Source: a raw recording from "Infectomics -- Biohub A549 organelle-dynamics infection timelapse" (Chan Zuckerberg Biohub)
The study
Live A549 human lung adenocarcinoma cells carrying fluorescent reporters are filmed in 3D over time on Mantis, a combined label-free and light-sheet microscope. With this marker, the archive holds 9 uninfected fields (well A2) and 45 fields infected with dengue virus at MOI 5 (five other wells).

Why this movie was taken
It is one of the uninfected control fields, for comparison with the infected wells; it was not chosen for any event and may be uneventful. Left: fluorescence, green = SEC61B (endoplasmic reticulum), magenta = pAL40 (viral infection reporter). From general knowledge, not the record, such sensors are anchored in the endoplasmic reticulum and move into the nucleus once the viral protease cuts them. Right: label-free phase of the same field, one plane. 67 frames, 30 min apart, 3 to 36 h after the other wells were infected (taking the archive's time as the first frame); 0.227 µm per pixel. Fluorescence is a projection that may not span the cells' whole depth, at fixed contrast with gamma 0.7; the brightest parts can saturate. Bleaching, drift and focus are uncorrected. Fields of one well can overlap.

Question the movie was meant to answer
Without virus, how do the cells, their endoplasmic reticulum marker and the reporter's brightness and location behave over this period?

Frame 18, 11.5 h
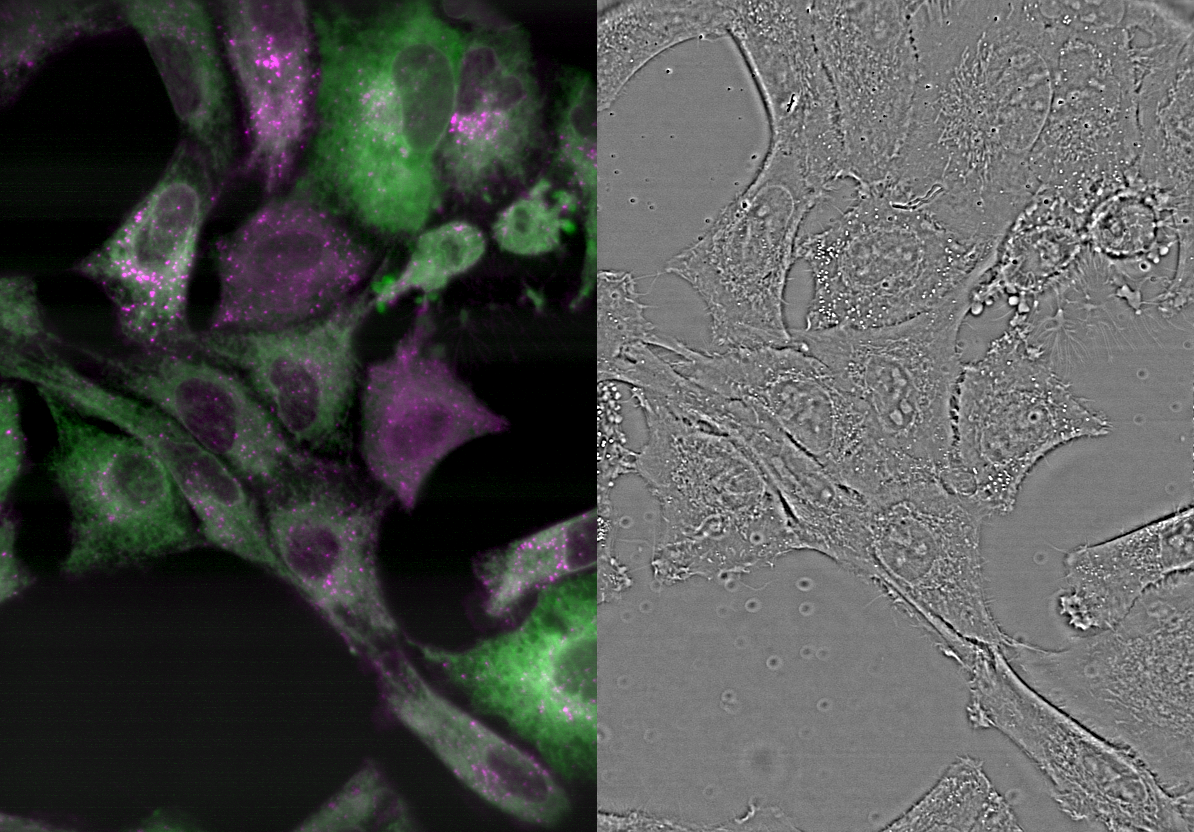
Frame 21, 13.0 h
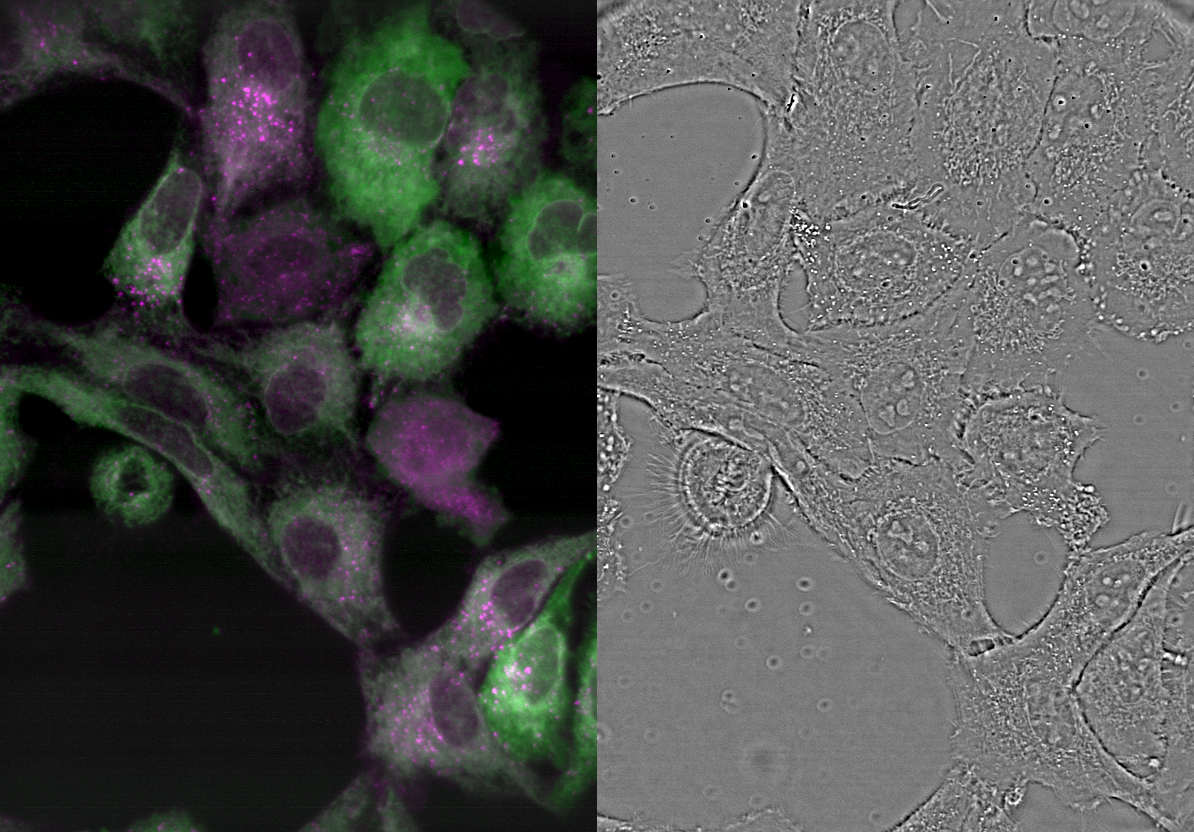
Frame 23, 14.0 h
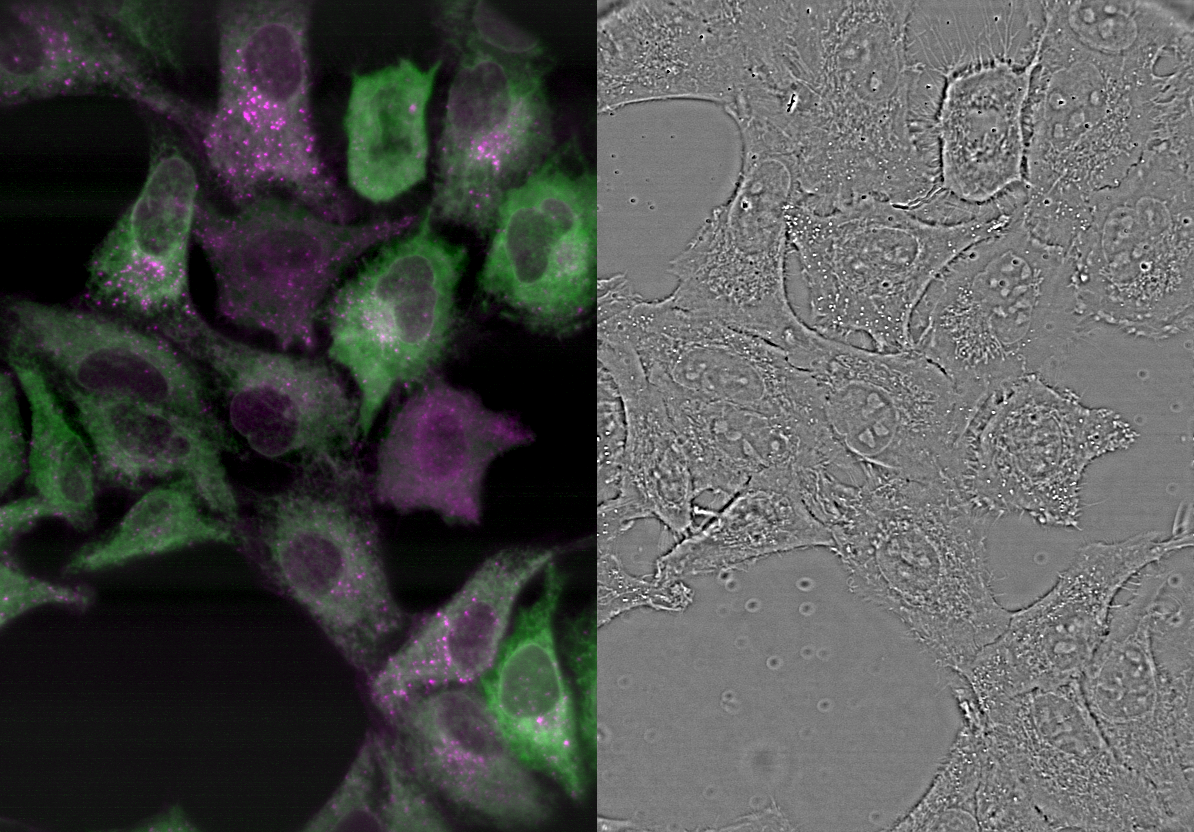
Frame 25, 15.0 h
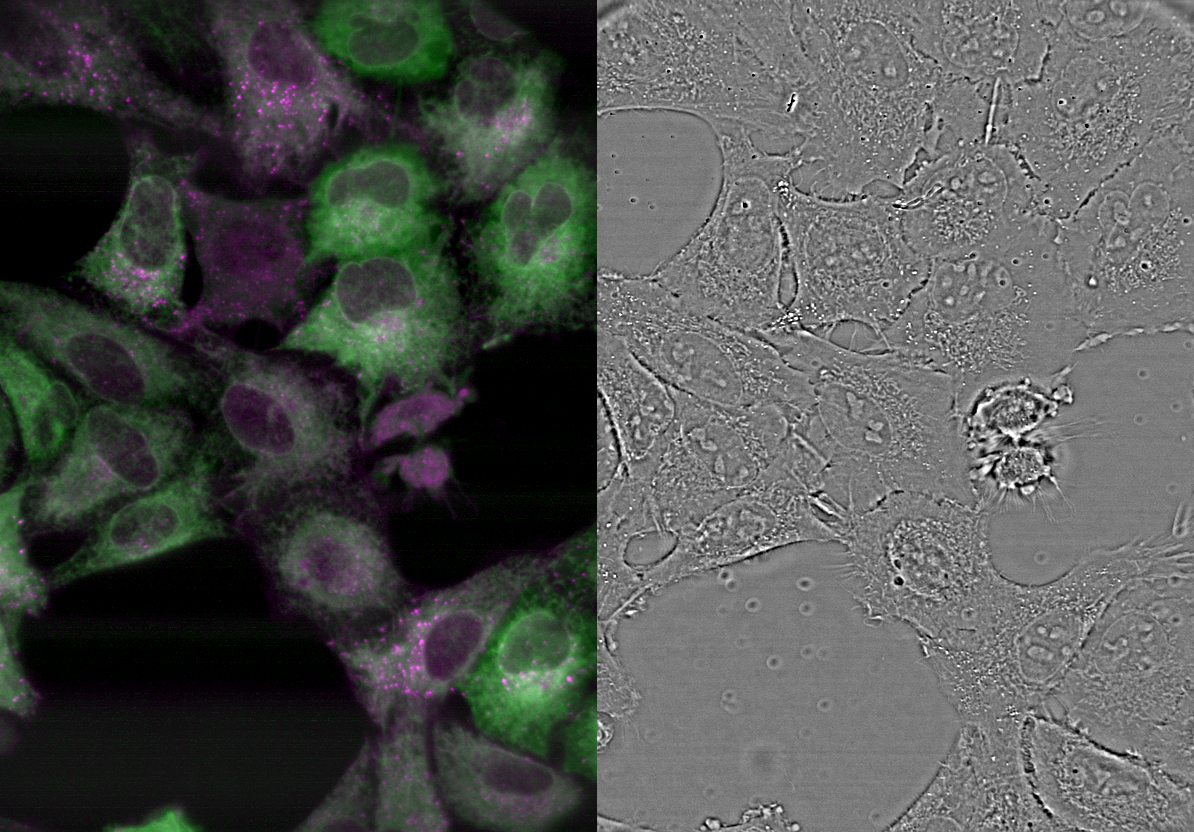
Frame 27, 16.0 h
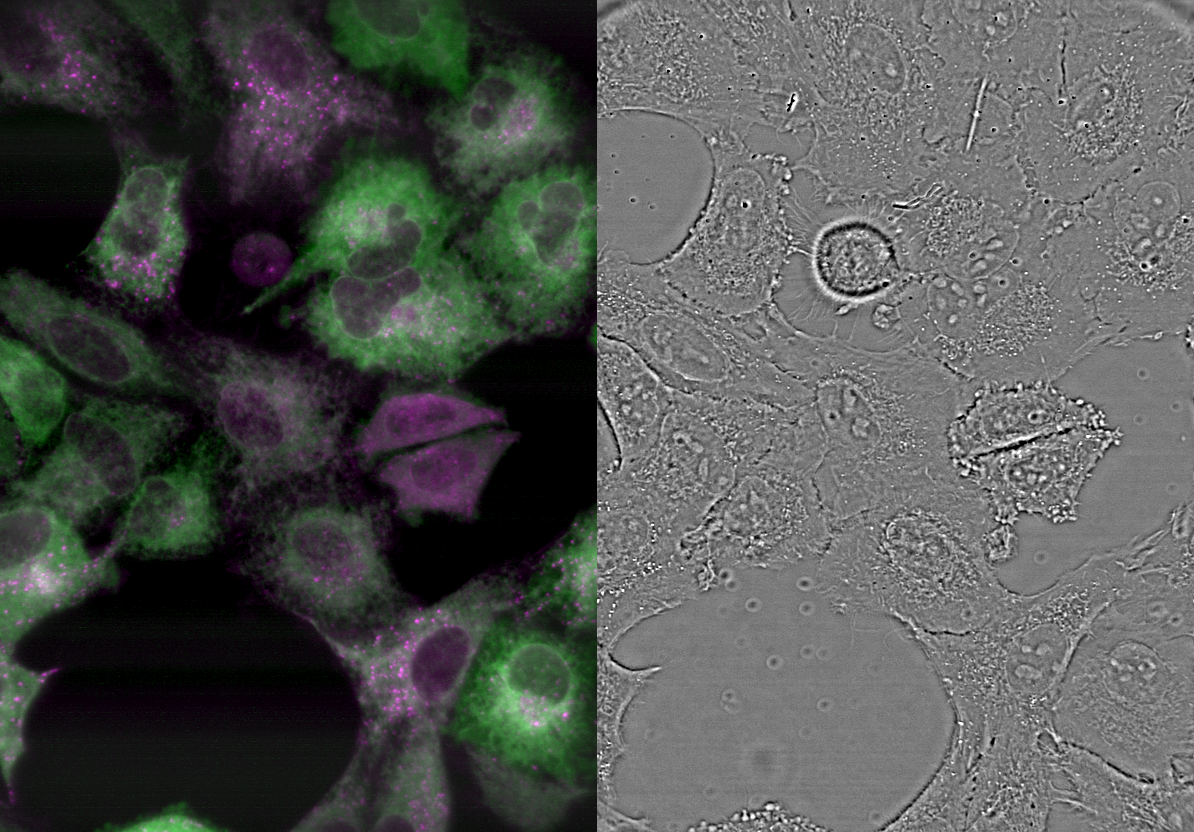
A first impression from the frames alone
A SEC61B-rich lineage re-forms lobed nuclei after mitosis in two successive generations, then largely smooths them. Frames: the daughters have lobed nuclei at 12-13 h, and one of them becomes smoother. After the next division in this lineage both nuclei are multilobed at 31-34 h, with SEC61B-positive septa between the lobes. By 36 h the lower nucleus is a smooth oval, while the upper keeps a small separate-looking lobe. Several SEC61B-poor cells, such as the compact and flat cells, give smoother nuclei after division. Established: mitotic ER must be cleared from chromosomes for a single nucleus to form, and excess membrane can disturb segregation. Inference: high SEC61B or abundant ER may leave membrane between chromosome groups, and interphase fusion or remodelling may then repair it. If so, this ER marker perturbs control nuclei and could mimic a viral effect on the ER.

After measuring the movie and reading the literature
Folded nuclei follow many uninfected cell divisions
One cell family rebuilt folded, many-lobed nuclei after two successive divisions, but 16 of 57 scored divisions in five uninfected fields did so too, without a significant link to marker brightness, and some of the 'lobes' are grooves seen in a flattened image.

The deciding tests cannot be run here: there are no untagged cells, no DNA or lamin label and no 3D stacks. The one test that could be run, lobing against SEC61B brightness, gave a weak, non-significant relation.

The first reader saw a SEC61B-rich family rebuild lobed nuclei after two successive divisions and suspected the marker, or abundant ER. The events are real in that one family. An oval nucleus (frame 15) gives indented daughters, one with about three compartments at 24-25. A daughter divides at 56 and both offspring carry two to four compartments up to frame 66; at 67 one is oval and the other keeps a small separate-looking body.

Three points narrow the story. First, the fluorescence is a projection and produced some of it. Phase confirms lines at 60, 61 and 63, but at 65, when green shows two lobes, phase shows one smooth oval; 46 is similar. Second, the nucleus was already folded at 50-55, before mitosis, and the final smoothing rests on the last frame. Third, such nuclei are frequent. Of 57 divisions scored in five uninfected fields of one well, 20 were smooth, 21 notched and 16 multilobed, with multilobed cases in every field. The relation to SEC61B was rho 0.195, p=0.147, and 0.11, p=0.44 without this movie; multilobed cases were 3/19, 8/19 and 5/19 from dimmest to brightest third.

Evidence against my reading: within this movie, the four multilobed divisions were all in SEC61B-rich cells and the six others were smooth, though three of the four are one family and measured levels overlap. Nearly all field coefficients were positive (one reached 0.65, p=0.06), and smooth cases had the lowest median SEC61B. A SEC61B-poor, reporter-rich pair elsewhere was strongly lobed at frame 60 but oval 30 min later, faster than the focal family, and its earlier division was smooth at once. Against the marker, very SEC61B-bright sisters there were lobed at first and smooth within two hours. Intensities include neighbours, dim rims are hard to see and one person scored, so a modest effect remains possible.

I favour ordinary folding of nuclei in these cells, perhaps with a family trait such as ploidy or lamina state; both causes are inferred. The nearest opened paper shows lobulated nuclei in cancer lines and their increase in TGF-beta-treated A549 (PMC11647624); reversible folds on rounding are also known (PMC13650492). Tethered ER can give multilobed nuclei, but tagged Sec61beta lowers the endogenous protein, so brightness need not mean more ER (PMC9066052). What remains is a practical count: bent nuclei in these control fields occur without virus.

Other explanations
Tests that would decide come first, and none can be run here: untagged or endogenously tagged A549, a DNA label, lamin, a second ER marker, and the raw 3D stacks.
1. High SEC61B or abundant ER leaves membrane between chromosome groups (first reader), about 15%. For: main-movie split; positive but non-significant trends (rho 0.195, p=0.147). Against: trend nearly gone without the movie that suggested it (0.11, p=0.44), middle third worse than high third (8/19 versus 5/19), lobing in a SEC61B-poor pair, and very SEC61B-bright sisters that were lobed at first yet smooth within about 1.5-2 h (field_A_2_001002, frame 3 division). Tag brightness is not ER amount. A modest effect is not excluded by n=57 and a noisy intensity measure.
2. Missegregation, high ploidy or a lamina trait in this family, about 20% as the main cause for this family. For: persistence, relatives alike, separate-looking body at 67. Against: no DNA label and 30 min steps, so no lagging chromosome could be seen; the body may be a fold tip.
3. Projection alone: rejected as the whole cause (phase lines at 60, 61, 63), accepted for 65 and probably 46.
4. Phototoxicity or reporter load: not testable without dark or untagged cells.
1 and 2 can act together with folding.

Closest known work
Nearest: PMC11647624 (opened): about 80% of MDA-MB-231 nuclei are crumpled or lobulated, and TGF-beta increases dysmorphic nuclei in A549, vimentin-dependent. Same: lobed nuclei, A549. Differs: fixed cells, no division history, no ER marker.
PMC13650492 (opened, one passage): nuclear wrinkles are dynamic, reversible at low density and induced by acute cell rounding. Same: reversible folds. Differs: MCF10A and RPE1; the passage does not concern mitosis.
PMC9066052 (opened, passages): misaligned chromosomes ensheathed by ER (GFP-Sec61beta in RPE-1, mCherry-Sec61beta in DLD-1) missegregate; cites Champion 2019 for multilobed nuclei after tethering endomembranes to chromosomes before mitosis; notes mCherry-Sec61beta lowers endogenous Sec61beta. Differs: forced misalignment, no dose series.
PMC10690229 (abstract opening only): CTDNEP1-NEP1R1 restricts ER expansion; not a test of this.
What is left as new: a live count of post-mitotic lobing against SEC61B brightness in A549, with a null or weak result, and one two-generation example. Not found in 10 searches of open-access titles and abstracts.

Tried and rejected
Threshold outlining of nuclei: failed, outlines leaked. Phase-variance mitosis detector: over 200 candidates per field, unspecific, replaced by eye. Time of division as predictor: rho -0.13, p=0.32; reporter level: rho 0.10, p=0.47. Three divisions unscorable. Infected wells not scored. Last search not run, limit reached, so the original ER-tethering paper was not opened.

